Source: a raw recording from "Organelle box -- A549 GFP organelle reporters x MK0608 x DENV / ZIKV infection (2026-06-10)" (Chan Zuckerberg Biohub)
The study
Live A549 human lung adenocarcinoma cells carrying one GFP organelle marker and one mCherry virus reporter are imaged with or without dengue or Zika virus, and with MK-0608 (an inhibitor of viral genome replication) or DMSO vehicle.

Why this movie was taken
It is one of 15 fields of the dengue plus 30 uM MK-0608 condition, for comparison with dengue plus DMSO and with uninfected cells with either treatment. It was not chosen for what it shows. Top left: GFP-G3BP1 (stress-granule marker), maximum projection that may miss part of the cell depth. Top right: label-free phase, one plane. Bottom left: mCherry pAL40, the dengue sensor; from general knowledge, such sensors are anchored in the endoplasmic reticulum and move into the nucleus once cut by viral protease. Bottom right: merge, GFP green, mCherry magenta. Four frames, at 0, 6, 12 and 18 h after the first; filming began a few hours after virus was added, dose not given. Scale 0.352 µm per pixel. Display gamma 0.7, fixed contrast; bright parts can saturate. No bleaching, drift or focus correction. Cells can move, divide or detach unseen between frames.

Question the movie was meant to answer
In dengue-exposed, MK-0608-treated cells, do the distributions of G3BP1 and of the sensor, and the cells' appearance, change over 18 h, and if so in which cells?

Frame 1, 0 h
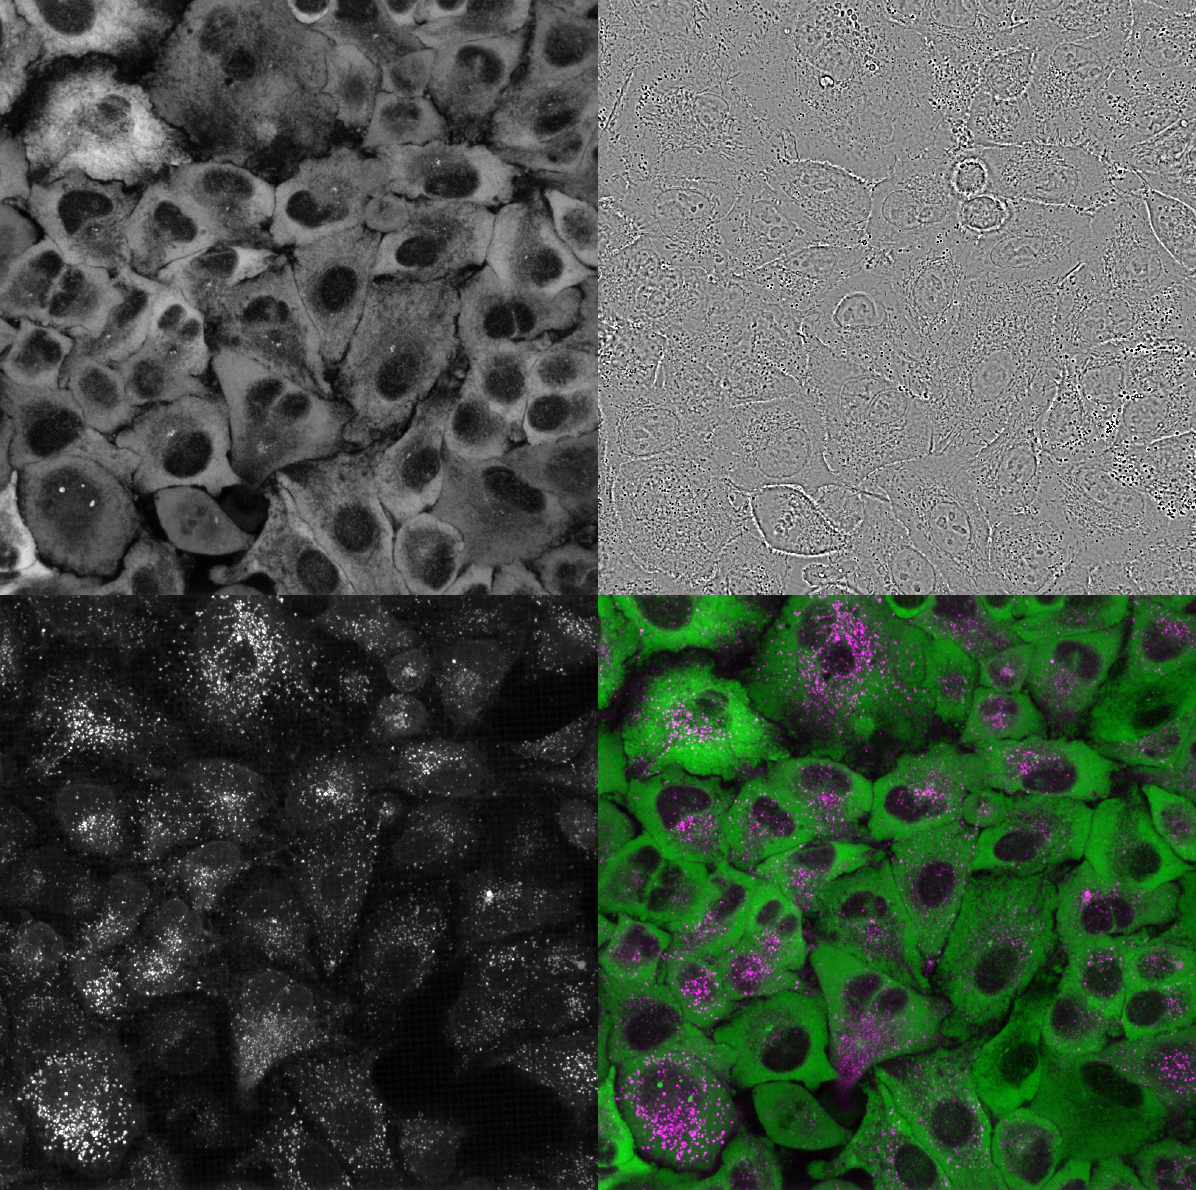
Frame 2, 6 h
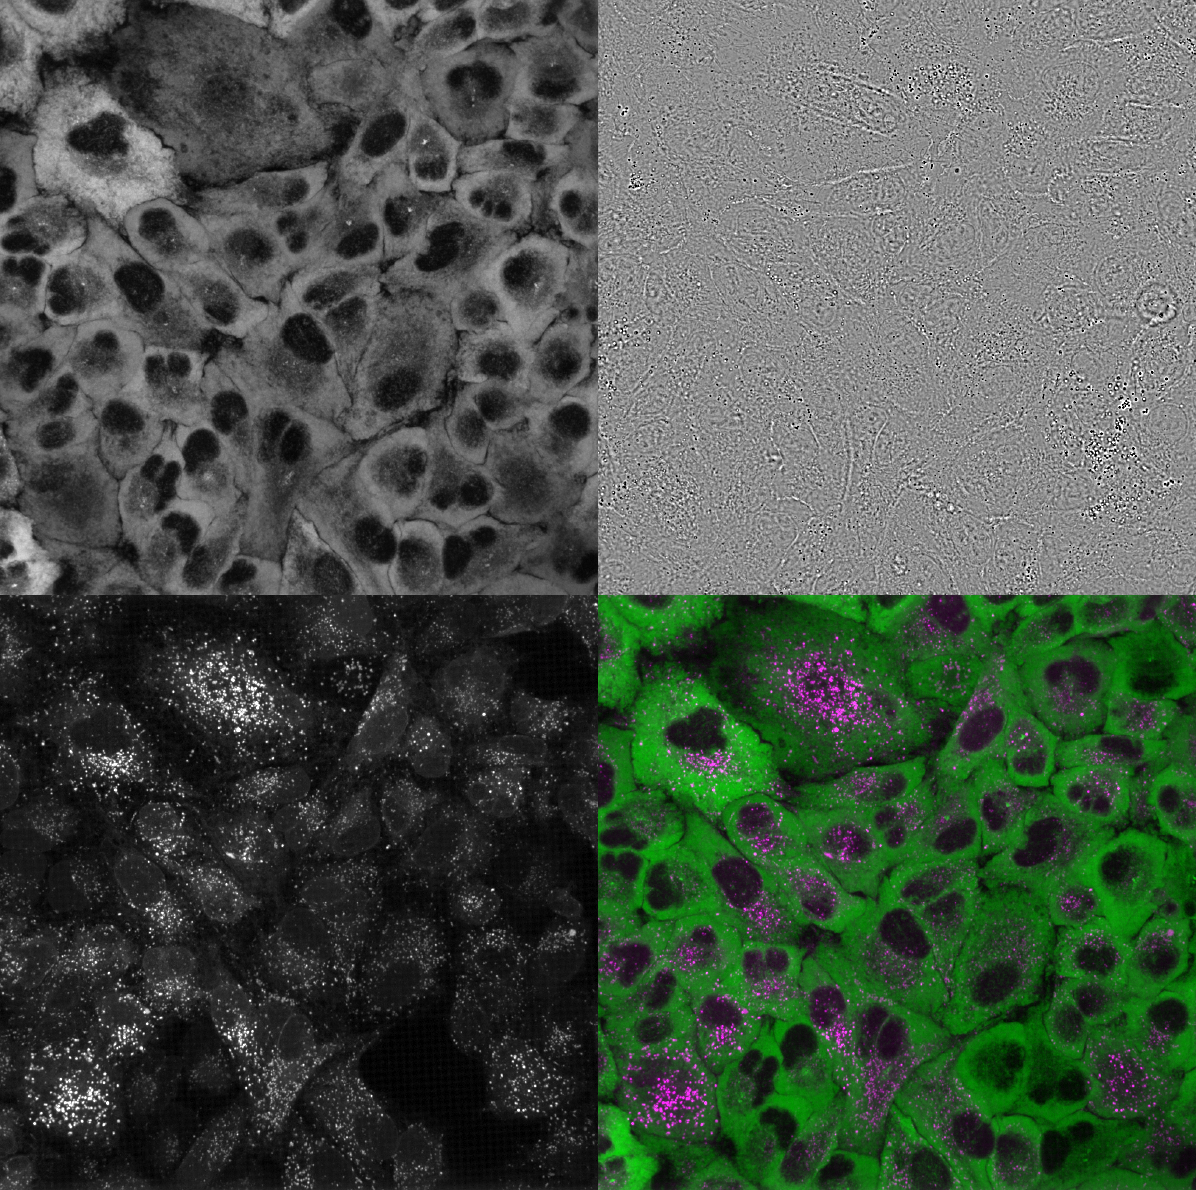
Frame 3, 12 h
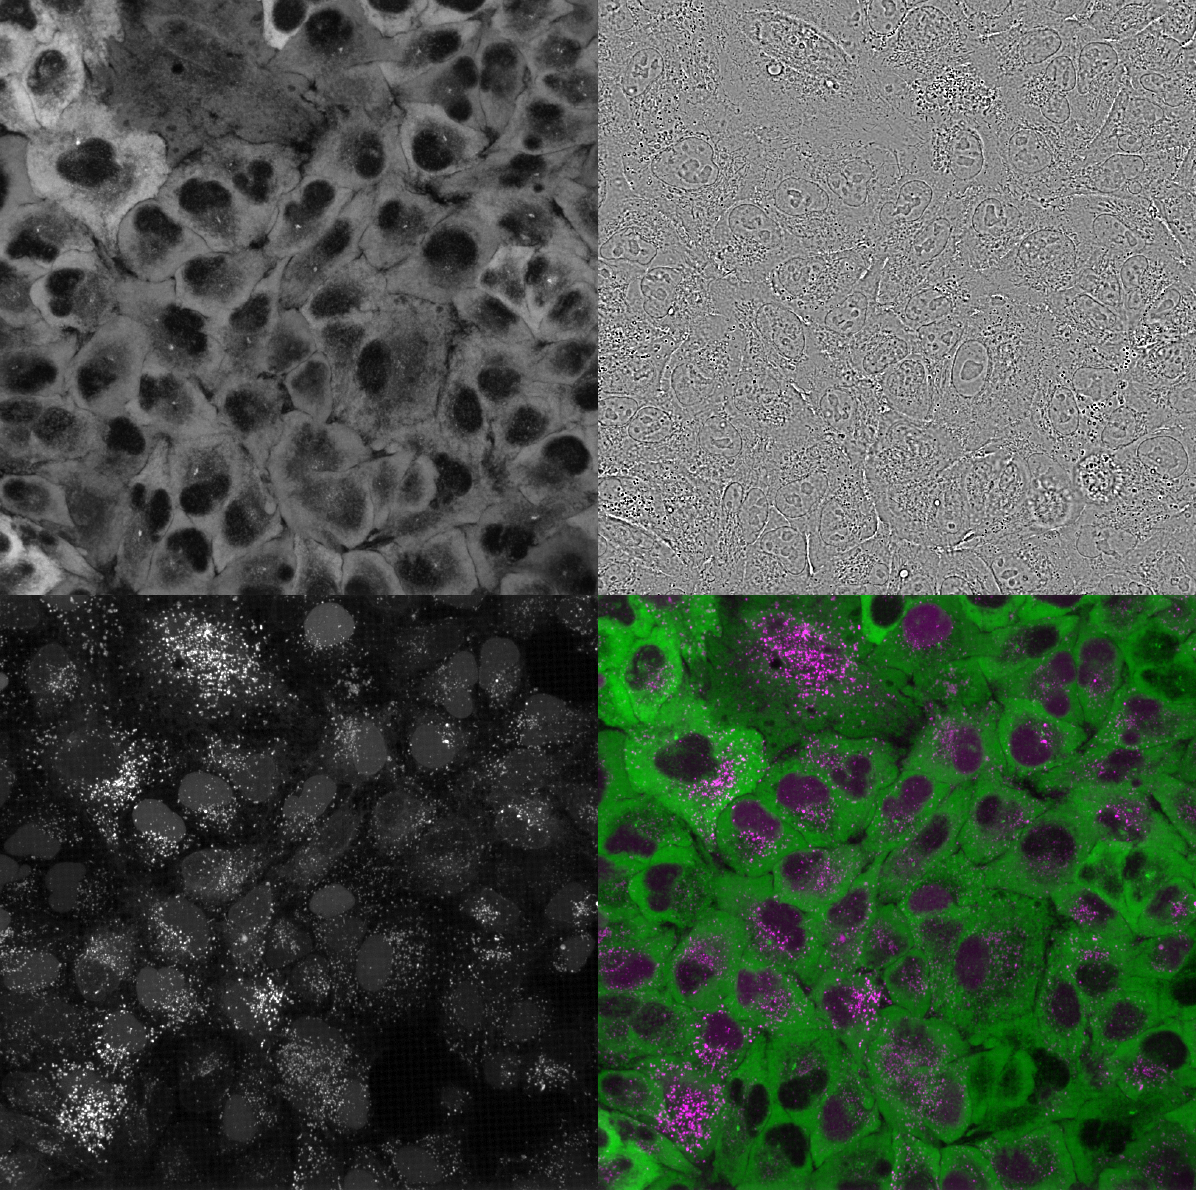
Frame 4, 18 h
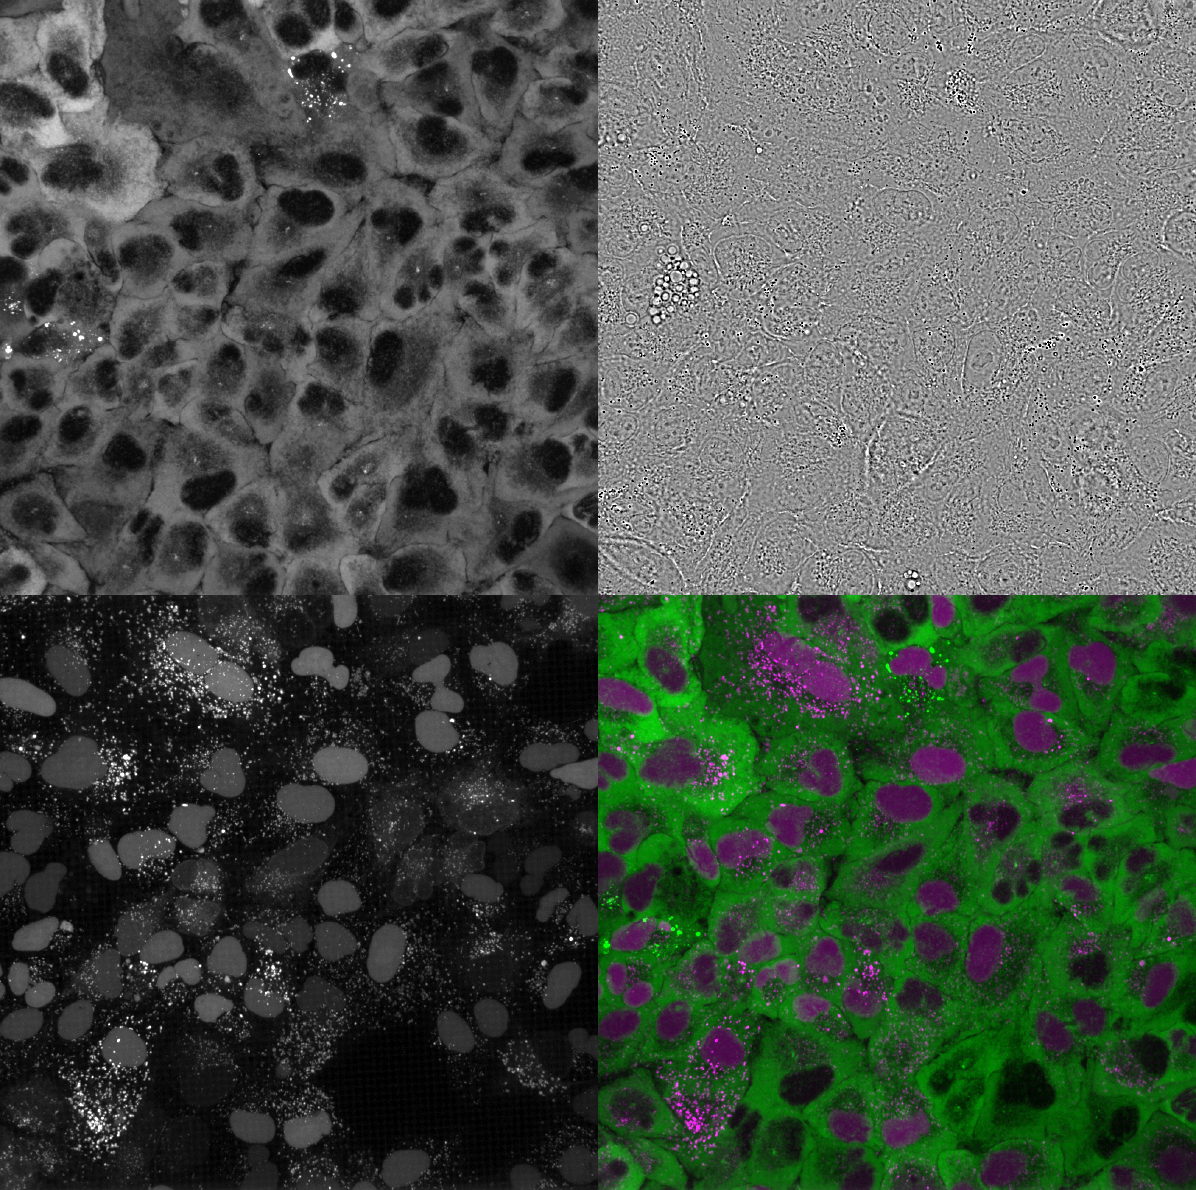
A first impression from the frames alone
Sensor cleavage is delayed and weakened by MK-0608, not abolished, and starts in many separate cells within one 12 h window. The frames show nuclei near or below their cytoplasm at 0 and 6 h, modest nuclear mCherry in many cells at 12 h, and strong nuclear mCherry at 18 h. The earlier notes report no comparable shift in uninfected fields and a shift about 6 h earlier with dengue plus DMSO. A replication inhibitor should cap the supply of protease, so a late rise needs an explanation. Either some genomes escape the drug, or a little protease from incoming RNA slowly fills a nuclear mCherry pool that does not drain. These predict different curves: accelerating per cell for escape, roughly linear or saturating for incoming genomes. Four time points cannot tell them apart.

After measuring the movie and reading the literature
Dengue sensor fires late despite replication blocker
In one well of dengue-exposed human lung cells given a drug meant to block copying of the viral genome, the sensor of viral protein-cutting still moved into the nucleus in 68 of 86 measured cells by 18 hours, some 6 to 10 hours later than in one well without the drug, as a partial block would give.

The main limit comes first: each condition is a single well, so the lag described here lies between two wells, and its cause was not tested.

The mCherry sensor is thought to sit on the endoplasmic reticulum until the dengue protease cuts it, after which it enters the nucleus. In dengue plus 30 uM MK-0608, nuclei are no brighter than their surroundings at 0 and 6 h, moderately filled at 12 h and strongly filled in many cells at 18 h. With nuclei outlined from the G3BP1 channel, cells above the nuclear-to-perinuclear cut-off number 1/29, 3/33, 18/40 and 27/39 in the main movie and 0/30, 3/36, 28/42 and 41/47 in a second field of the well. Two dengue plus DMSO fields already show 15/22 and 15/19 at 6 h, and 28/28 and 37/38 at 18 h. Two uninfected fields, one with the drug, never exceed 3/49. In the main movie the cytoplasm empties while total mCherry is steady, so the sensor relocates. Projection, focus or bleed-through could distort absolute ratios but would not act in dengue wells alone.

By interpolation the drug well lags by about 6-10 h. Some results do not help: a mask-free correlation confirms the shift but cannot resolve the lag, and a cruder segmentation separates one DMSO field poorly at 6 h. Responding cells are not detectably clustered, with few cells. 'Weakened' is not shown apart from 'delayed', though a wider spread between cells hints at slowing.

The likeliest explanation is ordinary. The compound's quoted half-inhibitory concentration for flaviviruses including dengue is 5-15 uM, so 30 uM may slow genome amplification without abolishing it. A similar dengue reporter begins to move at about 8 h after infection, and in A549 cells Zika reporter cleavage rises with replication; a partial block would postpone this. Slow filling by protease from incoming genomes alone predicts more cleavage in the first 6 h than is seen, unless that protease appears late. Acceleration itself is not established, since the intervals are wide and medians of unsynchronised cells are not single-cell curves.

A lower effective virus dose in D3 remains possible: slightly more nuclei were found there at the start, although lateness within D3 does not follow local crowding. The record gives no dose and no time of drug addition.

No paper accompanies the data. The nearest paper opened, on the FlavER dengue reporter, showed no replication inhibitor in the passages read. What is left is a new case of a known kind: apparent partial inhibition by a nucleoside analogue, seen as a delay. A replication-dead genome, replicate wells, a dose series and frequent imaging would make it say more.

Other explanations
1. Well-to-well difference in effective virus dose, cell number or timing, with little drug effect: about 15%. For: one well per arm; more nuclei were found in D3 than C3 at 0 h (31 and 34 against 30 and 27; 73 and 80 against 62 and 58), so virus per cell may have been lower. Against: within fields, N/C at 12-18 h does not track local nuclear spacing in D3 (rho -0.07 to 0.27, p 0.09-0.91); the lag is large. Not excluded.

2. Protease from incoming genomes only, replication fully blocked: about 10%. For: input RNA is translated before replication and a stable nuclear pool can integrate little protease. Against: almost no signal in the first 6 h, deep cleavage by 18 h. Survives if that protease appears late or must pass a threshold.

3. Drug added late or losing activity: about 4% as sole cause. The time of addition is not in the record; in Zika, 7DMA lost potency when added after about 10 h.

4. Artefact: about 1%. Expression rise, focus, bleed-through, drug-induced leakage and projection are addressed by uninfected wells processed alike, which stay flat with and without MK. GFP is a maximum projection and the depth handling of mCherry is not stated, so absolute N/C values may be distorted and nuclei lying under bright cytoplasm may be missed. Neither predicts a change in dengue wells alone. Bleaching would lower, not relocate, signal.

'Weakened' apart from 'delayed' is not shown. Median N of responding cells at 18 h in D3 (145, 124) resembles C3_2 at 6 h (136) and is below C3 at 12-18 h (198-222), as a pure lag would give. The wider spread in D3 at 18 h (IQR of log2 N/C 2.0-2.15, DMSO 0.75-1.4 from 6 h) hints at slowing or scattered onset.

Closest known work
Nearest: PMC9640912 (opened, passages). ER-anchored, protease-released nuclear reporter FlavER in living dengue-infected cells; translocation from about 8 h after infection, then rising; images every 20 min. Same: sensor logic and virus. Differs: no replication inhibitor in the passages read. Left as new: only the lagging shift under this drug, in one well.

PMC4862633 (opened, passages): 7DMA (the same compound as MK-0608) against Zika; quotes EC50 5-15 uM for other flaviviruses including dengue; antigen fully blocked only above the lower doses (5.6 and 2.8 uM); potency lost when added after about 10 h; delays disease in mice. Same: drug, partial or delaying effect. Differs: Zika, no live protease sensor in the passages read.

PMC5850402 (opened, passages): A549 cells with a Zika protease reporter; nuclear signal by 10 h, cleavage from 8 h rising with replication and dose. Same: cell line and readout. Differs: Zika, no nucleoside inhibitor in the passages read.

PMC12336820 (opened, passages): fluorescent protease reporters in dengue-infected U2OS cells, lysed at 12 and 24 h; no replication inhibitor in the passages read.

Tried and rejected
- First segmentation (single GFP threshold) also outlined gaps between cells and diluted the ratios; replaced by a multi-threshold, shape-filtered version. Both show a late MK shift and an earlier DMSO shift, though with the first one C3_2 at 6 h (median 1.06) was hardly separated from MK (0.90, 0.96).
- Mask-free correlation: confirms the shift, too coarse to confirm the lag.
- Single-cell tracking: not attempted, because cells move and divide within 6 h and consecutive frames correlate at only 0.15-0.29.
- Linear against accelerating curves: intervals overlap, no choice claimed.
- Crowding as the reason for late cells within D3: no relation at 12-18 h. Nuclear area correlates weakly in D3_13 at 18 h (rho 0.37, p 0.01), but as strongly in uninfected cells, so it may be a mask effect.
- Drug alone as a cause of nuclear signal: rejected.

